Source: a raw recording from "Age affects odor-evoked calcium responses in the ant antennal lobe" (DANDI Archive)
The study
The authors image odour responses throughout the antennal lobe of living clonal raider ants (Ooceraea biroi) by volumetric two-photon microscopy, to ask whether odour coding differs between ants about two weeks old (nurse-like) and two months old (forager-like). Stimuli are five general odorants and two alarm pheromones at 3% or 48%, or paraffin oil solvent.

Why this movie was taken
It is one of many ant, odour and concentration trials; nobody chose it for what it shows. A 61-day-old worker gets 3% ethanol, a general odorant, triggered from 2.4 to 7.4 s. GCaMP6s in Orco-positive olfactory sensory neurons reports calcium in their axons in the glomeruli. Right lobe; up is lateral, right anterior (the picture may be rotated or mirrored). Top: mean of 4 planes, 25-70 µm deep; bottom: 4 planes, 85-130 µm; glomeruli outside these are missed. Left: fluorescence, separate contrast per row. Right: dF/F against the first 3 volumes (dark grey none, brighter a rise, black a fall). 40 volumes, 1.21 s apart, 0 to 47.18 s; 0.385 µm per pixel. Planes were aligned in x and y only: depth shifts can cause flicker or lobe-wide mottling, and bleaching slow dimming.

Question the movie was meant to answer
Does calcium in the glomeruli change around the ethanol stimulus, and if so where, when and for how long?

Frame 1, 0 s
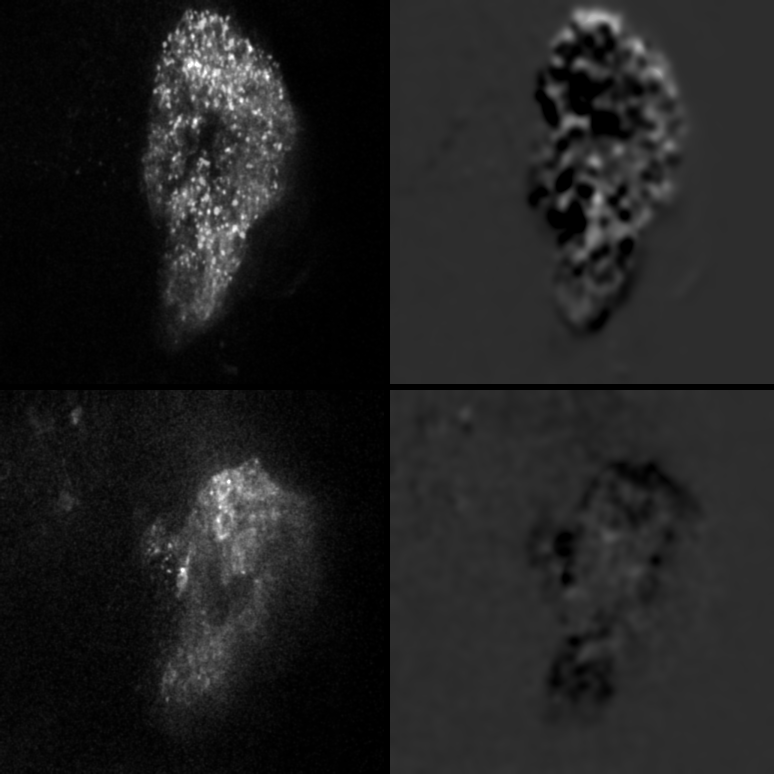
The ant's olfactory sensory neurons are at rest, about 2.4 s before ethanol is triggered. Their cell bodies sit in the antenna, where odorant receptors work with the co-receptor Orco as odour-gated cation channels. Their axons run to the antennal lobe, and in insects generally those sharing a receptor converge on the same glomerulus, where they contact projection and local neurons. An odour is thus read as a set of active glomeruli. When spikes reach the terminals, calcium enters and GCaMP6s brightens, so this trial asks which glomeruli, if any, weak ethanol recruits in an older, forager-aged worker.

Labelled axons fill the superficial lobe densely with bright puncta, probably terminal swellings or reporter accumulations. Deeper, the signal is dimmer and surrounds a darker core, probably neuropil poor in Orco axons; scattering also blurs glomerular borders there.

The strong superficial dF/F pattern is not an odour response: rises and falls intermingle at the scale of the puncta across the lobe, and this volume belongs to its own baseline. The tissue probably sat at a slightly different depth than in the next two volumes. The deep planes show mostly weak falls, so no glomerulus is convincingly active yet.

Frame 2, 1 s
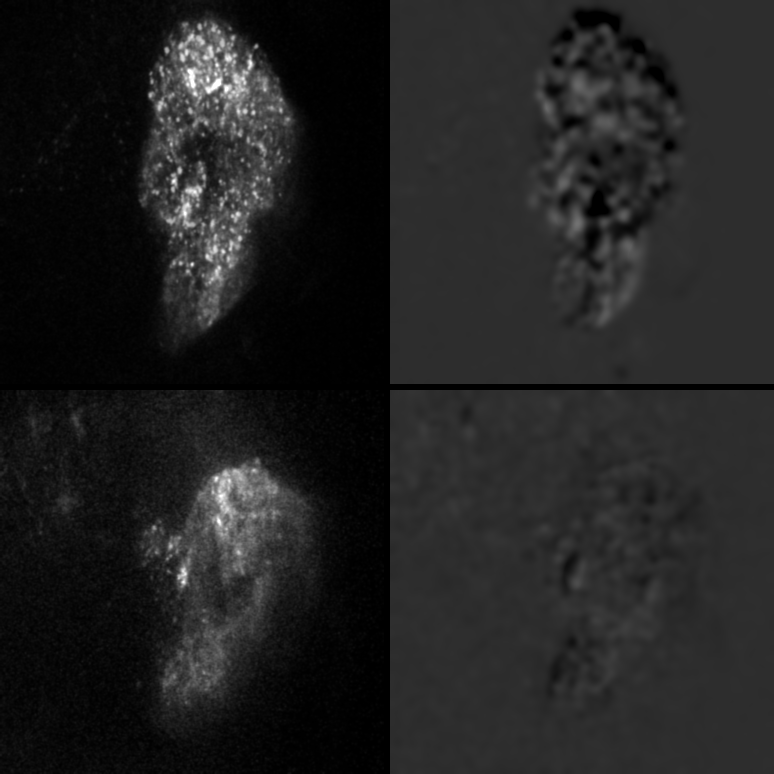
The sensory axons are still unstimulated, with ethanol about 1.2 s away, and the lobe appears to have moved rather than become active. The lateral rim of the superficial lobe, which read as a rise at 0 s, now reads as a fall. Meanwhile its outline has drawn in and a cluster of puncta beside a dark core has come into view on the posterior side. Calcium entering terminals would brighten whole glomeruli in place, not swap one set of puncta for another, so this supports the depth shift suggested earlier. Haemolymph pumping or muscle activity in the head probably moves the brain, though the frames do not show the cause.

The deep axons sit close to baseline, their earlier falls mostly gone. Since both volumes contribute to the baseline, opposite signs are partly expected. A believable ethanol response will need to fill a glomerulus-sized patch and persist over several volumes, especially superficially.

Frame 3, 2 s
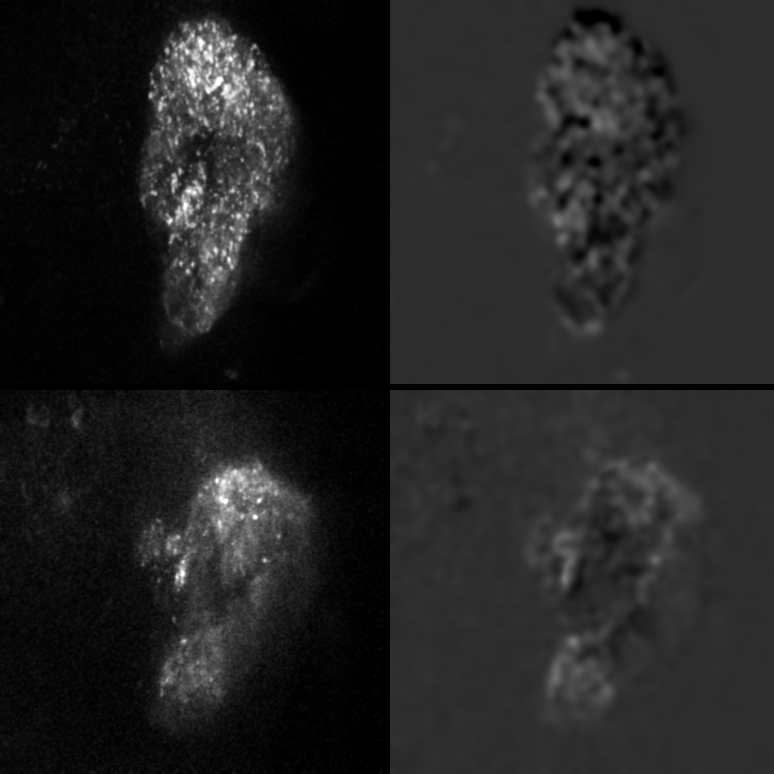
The lobe is still moving in depth just as ethanol is triggered, and its sensory axons show no convincing odour response. In the deep planes the lateral rim, a thin posterior streak and the medial lobule rise, while the central core and the band along the medial lobule's anterior side fall weakly. Discrete puncta have appeared laterally and medially where the axons looked smoother at 1 s, so shallower, punctate tissue has probably moved into these planes. The superficial medial tip has also become a rounded outline, again a different section through the axons.

The medial lobule is the one patch broad enough to resemble glomerular activation. However, it has climbed steadily from about 15% below baseline at 0 s to near baseline at 1 s and 18% above it now, so its rise was under way before any odour, and it brightens together with new puncta. Odour must still reach the antenna, and spikes and GCaMP6s add a further short delay, so a response this early is unlikely. This last baseline volume would also dilute any real onset; persistence in the next volumes is the test.

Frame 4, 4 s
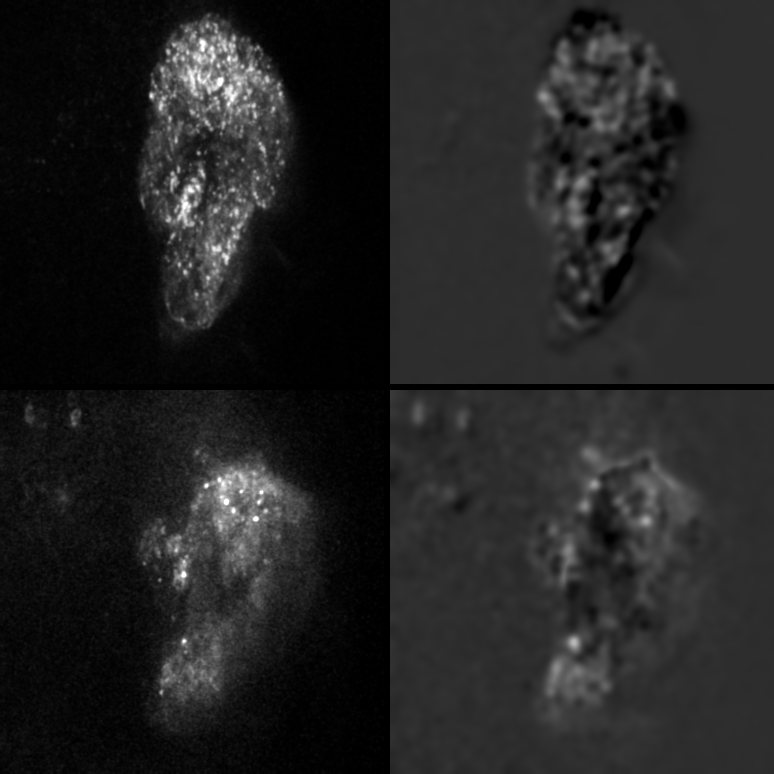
About 1.2 s after the ethanol trigger, enough time for an early response if odour has reached the antenna, the sensory axons still show no clear odour-driven calcium rise. The strongest new signal is a fall along the anterior edge of the superficial medial lobe, with another at the anterior-lateral margin. Bright puncta that reached this medial edge at 2 s now stop short of it, leaving a dim strip, so the lobe has probably shifted or tilted in depth. Inhibition of axon terminals could lower calcium, but would be expected to follow glomeruli rather than a thin strip of the lobe's border.

In the deep planes, the medial lobule grows further, from about 18% to 25% above baseline, passing one step of the persistence test. However, this continues a climb that began before the trigger, the anterior-lateral rim rises with it, and newly bright puncta and small ring-like structures outside the lobe again indicate a changed section. A weak response there remains possible but unproven.

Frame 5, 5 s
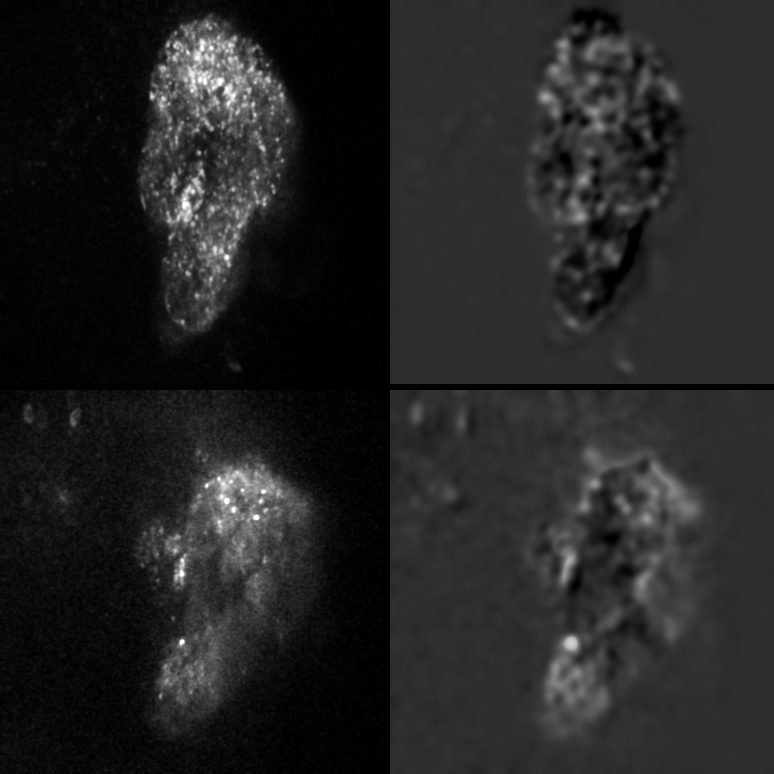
A first candidate for an ethanol response appears about 2.4 s after the trigger. Deep sensory axons along the anterior margin, midway between the lateral cap and medial lobule, brighten as a smooth patch, from about 11% above baseline at 4 s to 28%, and in raw fluorescence a small rounded area on its inner side now stands out from the dim neuropil. Unlike earlier changes it is broad and not punctate, as expected if ethanol opened receptor channels in one or a few neuron types and calcium entered their terminals.

Movement could still produce it: the medial lobule and anterior-lateral rim both climb to just over 30% in the same volume, so much of the deep section brightens together rather than one glomerulus. The patch is also brightest along its inner edge, and dark falls lie directly beside it. Persistence while ethanol continues, then decay, would favour a response.

Superficial axons keep their shifting mottling and the anterior-medial edge fall, with no glomerulus convincingly recruited.

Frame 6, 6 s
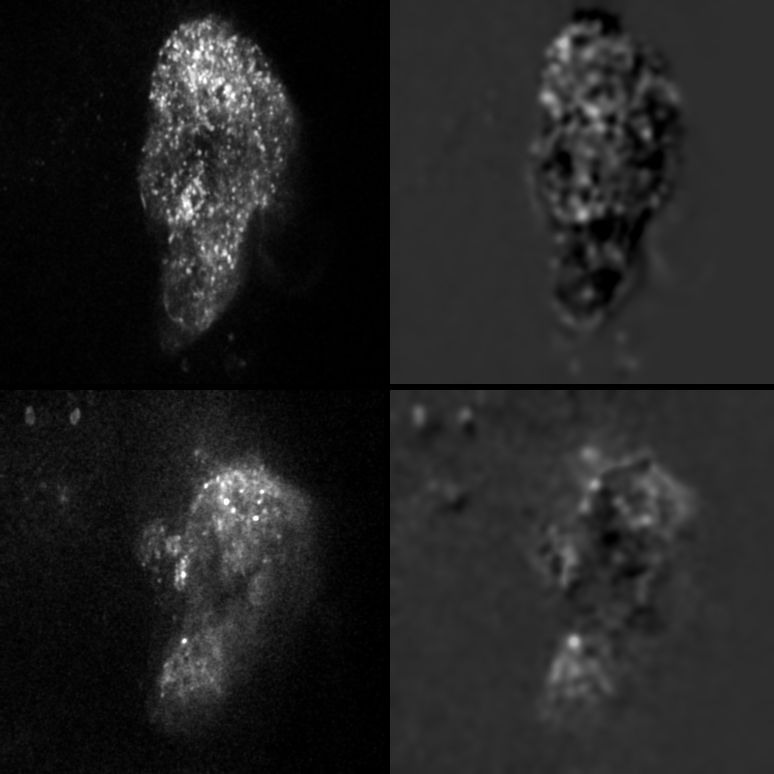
The candidate ethanol response has largely collapsed while the stimulus should still be on, about 3.6 s after the trigger. The broad rise in the deep anterior axons is back near baseline, leaving only a faint strip along its inner edge, and the rounded area there stands out less in raw fluorescence. Sensory neurons can adapt, but GCaMP6s decays slowly, so losing nearly the whole signal within one 1.2 s volume is hard to explain by calcium clearance alone. The medial lobule and anterior-lateral rim also lose more than a third of their rise in this volume, and the posterior streak fades, so the 5 s patch was more probably part of a brief depth shift than ethanol-driven activity.

In the superficial medial lobe, falls have spread from the anterior edge into patches near its base and tip, and its mean signal is now about 10% below baseline. Small structures just outside the tip have also changed, which favours movement over inhibition of the terminals. No glomerulus is convincingly recruited so far.

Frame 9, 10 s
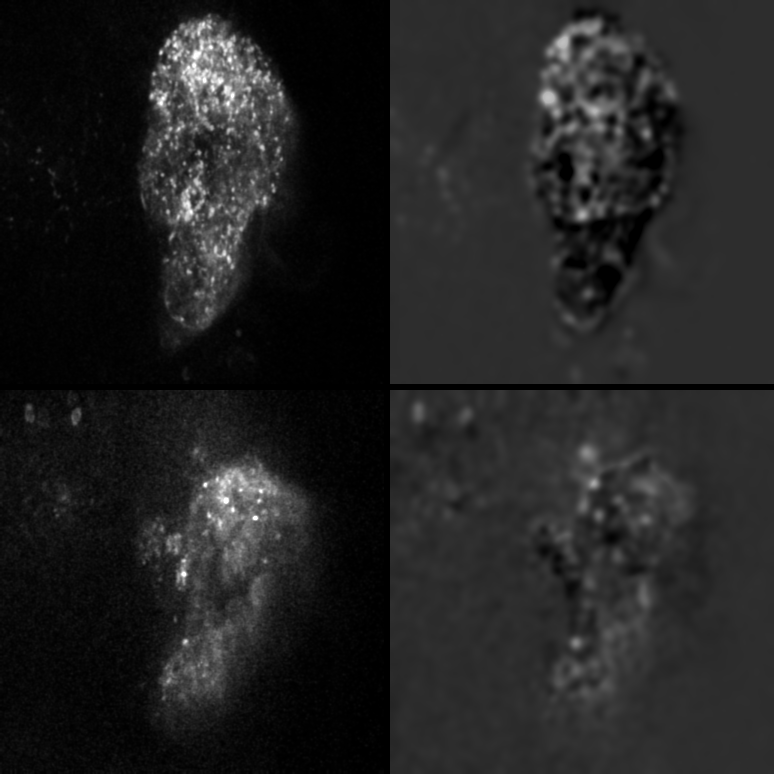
The deep sensory axons pass the end of the ethanol stimulus (7.4 s) without a clear odour-locked response, although the medial lobule briefly looks like one. It strengthens modestly at 7 and 8 s, then drops to weak mottling by 10 s. Terminal calcium falling after odour offset could do this, but the rise began before the trigger, and most of the drop takes one volume, fast for GCaMP6s. In that same volume the posterior cluster darkens and a band just anterior to the lobule brightens.

The small rounded area seen at 5 s also climbs back, from near baseline at 6 s to about 20% above it by 10 s. This build over several volumes starts while ethanol should still be on, so a slow or delayed response is possible. However, at 10 s its neighbours change in opposite directions, which also fits the brain revisiting a similar depth.

Superficially, the lobe has largely stopped drifting by 8 s, and its remaining pattern mainly records its offset from the moving baseline volumes. The medial lobe's falls outlast the stimulus, and a faint chain of puncta appears beyond the posterior edge, again favouring movement over odour-evoked inhibition.

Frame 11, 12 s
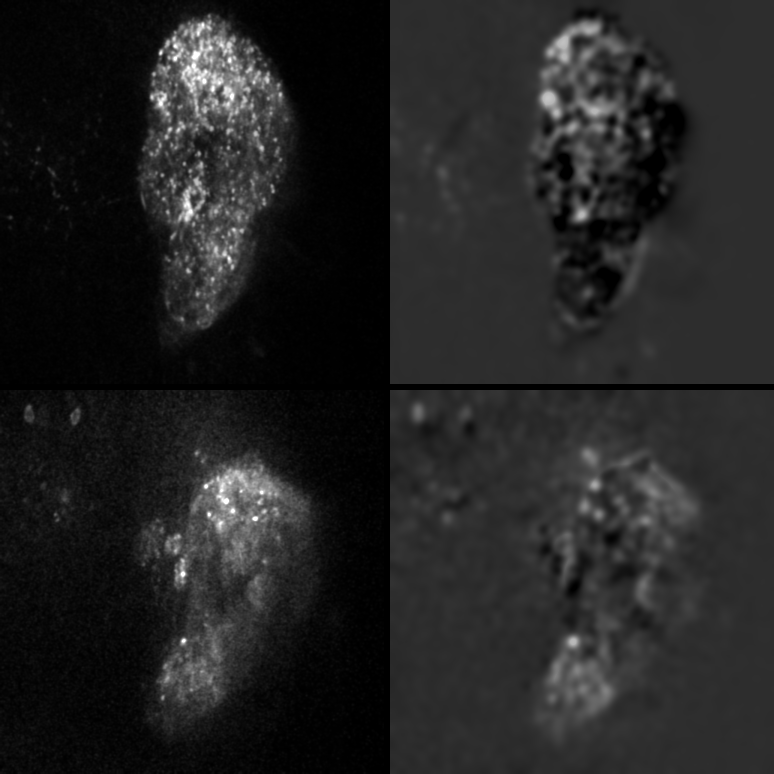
The sensory axons are now well past ethanol, about 4.7 s after it should have ended, and the deep medial lobule rises again. From weak mottling at 10 s it strengthens at 11 s and by 12 s is a well-filled, punctate patch, while the smoother band just anterior to it fades. A second rise without a second stimulus weakens the case that its earlier dip marked odour offset. Delayed or spontaneous firing remains possible.

Lobe movement still explains more. Over the same volumes the deep anterior-lateral rim regains the smooth oblique band it carried between 4 and 8 s, while at 12 s the superficial axons' fall deepens along the anterior margin. Farther medially, the thin edge fall gives way to a narrow rise. The anterior side has perhaps sunk, carrying shallower axons into the deep planes and leaving the superficial ones looking past the lobe's edge. The rim band is smooth enough to be glomerular calcium, so its persistence is worth following, but it brightens and dims with the lobule, which better fits a shared change of section.

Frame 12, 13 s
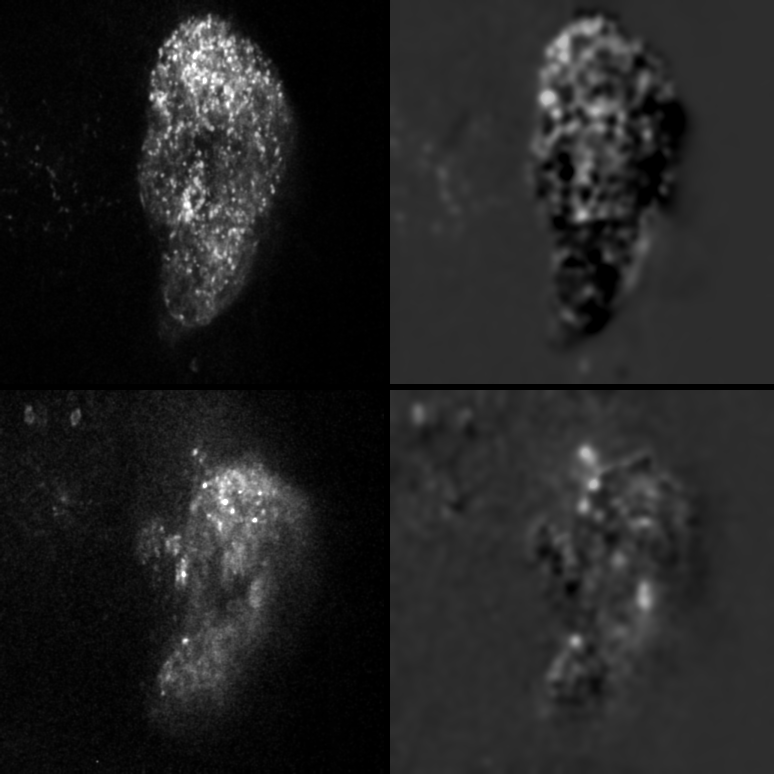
The deep sensory axons undo both rises of the previous volume about 5.9 s after ethanol should have ended, so neither looks like odour-evoked calcium. The medial lobule drops from a well-filled patch to weak mottling with falls on its anterior side, and the smooth anterior-lateral rim band largely disappears, failing its persistence test. Losing both within 1.2 s is again fast for GCaMP6s.

The small rounded area beside the dark core now brightens into a compact spot, from about 22% to 52% above baseline, with a weaker diffuse rise medial to it. It is glomerulus-like and clear in raw fluorescence, so spontaneous or delayed firing of one neuron type is possible. However, its brightest part lies about 2 µm farther medially than at 12 s, and when it stood out at 10 s the lobule dropped in the same way, which better fits a changed section.

Superficially, the medial tip draws in slightly and its edge becomes a fall, while the narrow edge rise survives nearer the lobe's base. A small structure appears beyond the tip, again favouring movement.

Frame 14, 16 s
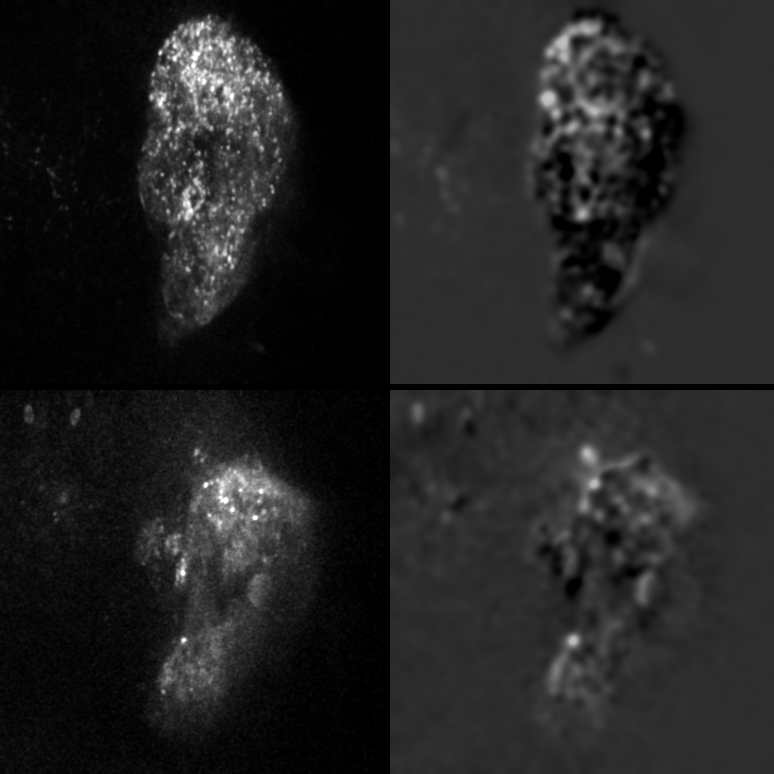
The deep sensory axons switch patterns again about 8.3 s after ethanol should have ended, still with no sustained, odour-timed calcium rise. The compact spot beside the dark core weakens sharply at 15 s, while the diffuse rise medial to it persists. By 16 s that rise is nearly gone, and the spot's place holds a broader, dimmer oval, sharply outlined in raw fluorescence with a fall on its lateral side. One neuron type firing should brighten and dim a glomerulus of fixed shape, so this is more probably one glomerulus sectioned at different levels. The anterior-lateral rim and medial lobule brighten together, as at 12 s, which again suggests the lobe revisiting similar positions.

My 13 s link was too simple: the rounded area can stand out while the lobule is raised, so at least several depths or tilts are involved.

Superficially, a small smooth rise appears at the medial lobe's base amid falls. It is glomerulus-like, but so far lasts only one volume.

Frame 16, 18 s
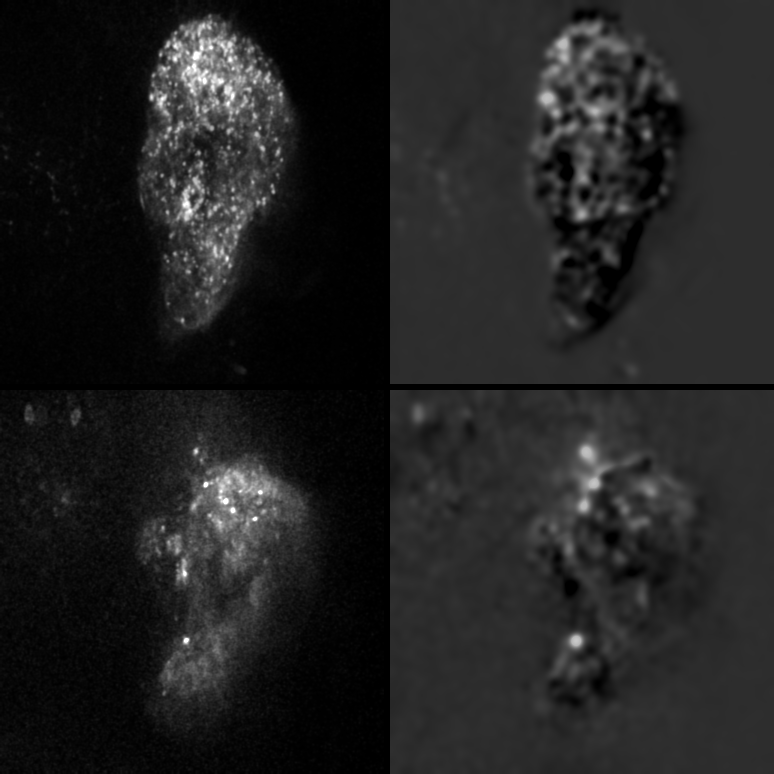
The deep sensory axons lose another round of rises by about 10.8 s after ethanol should have ended, and the order again does not suggest odour-driven calcium. The medial lobule stays raised at 17 s, then falls below baseline in one volume, while the bright punctum at its lateral end persists. Terminals sharing an input should not split this way, so the lobule was probably re-sectioned while one bright swelling remained in view. The anterior-lateral rim also holds at 17 s and fades by 18 s, and the oval beside the dark core dwindles steadily to a sliver.

The superficial medial lobe narrows at the same time: its anterior side draws in, leaving a strong edge fall, and the small structure beyond its tip changes position. This coupling between depths favours a whole-lobe tilt or shift. The smooth rise at the lobe's base largely fades at 17 s, so it fails its persistence test.

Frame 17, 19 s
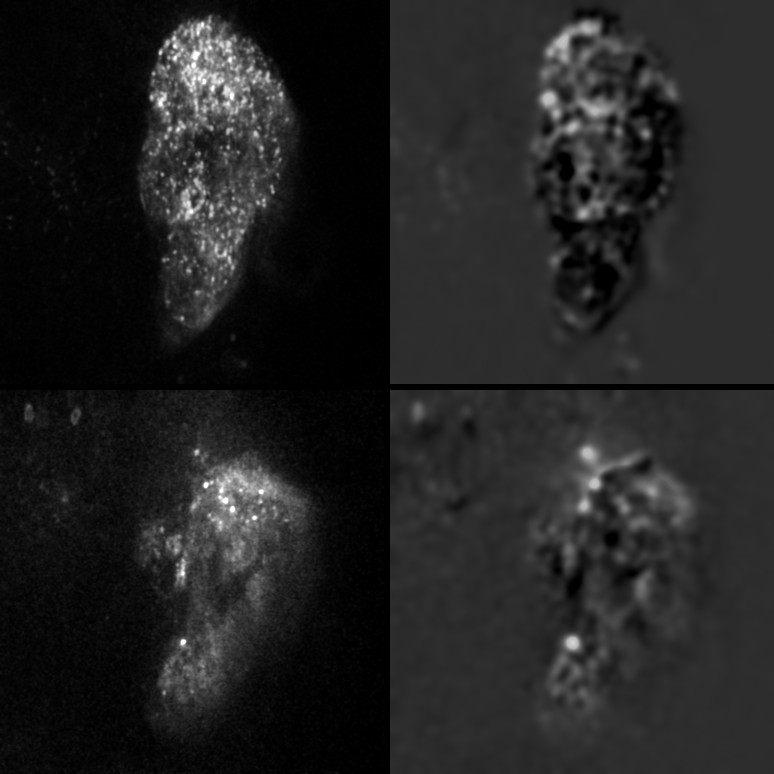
The deep sensory axons partly reverse the losses of 18 s, about 12 s after ethanol should have ended, so the renewed rises again do not follow the odour. The medial lobule returns from below baseline to a weak, mesh-like rise, the anterior-lateral rim brightens, and the sliver beside the dark core widens into an oval with a fall along its lateral side. This resembles the combination at 16 s, as expected if the lobe revisits a similar position. Coordinated spontaneous firing is possible but would not explain the accompanying displacement.

The bright punctum at the lobule's lateral end shifts slightly posteriorly while puncta in the lateral cap stay nearly fixed. The medial side is therefore moving relative to the lateral side, which refines the 18 s reading: tilt or local deformation fits better than a uniform shift.

Superficially, the medial lobe widens anteriorly again and its edge fall weakens, while falls deepen inside it. Structures beyond its tip also change, so re-sectioning remains likelier than inhibition.

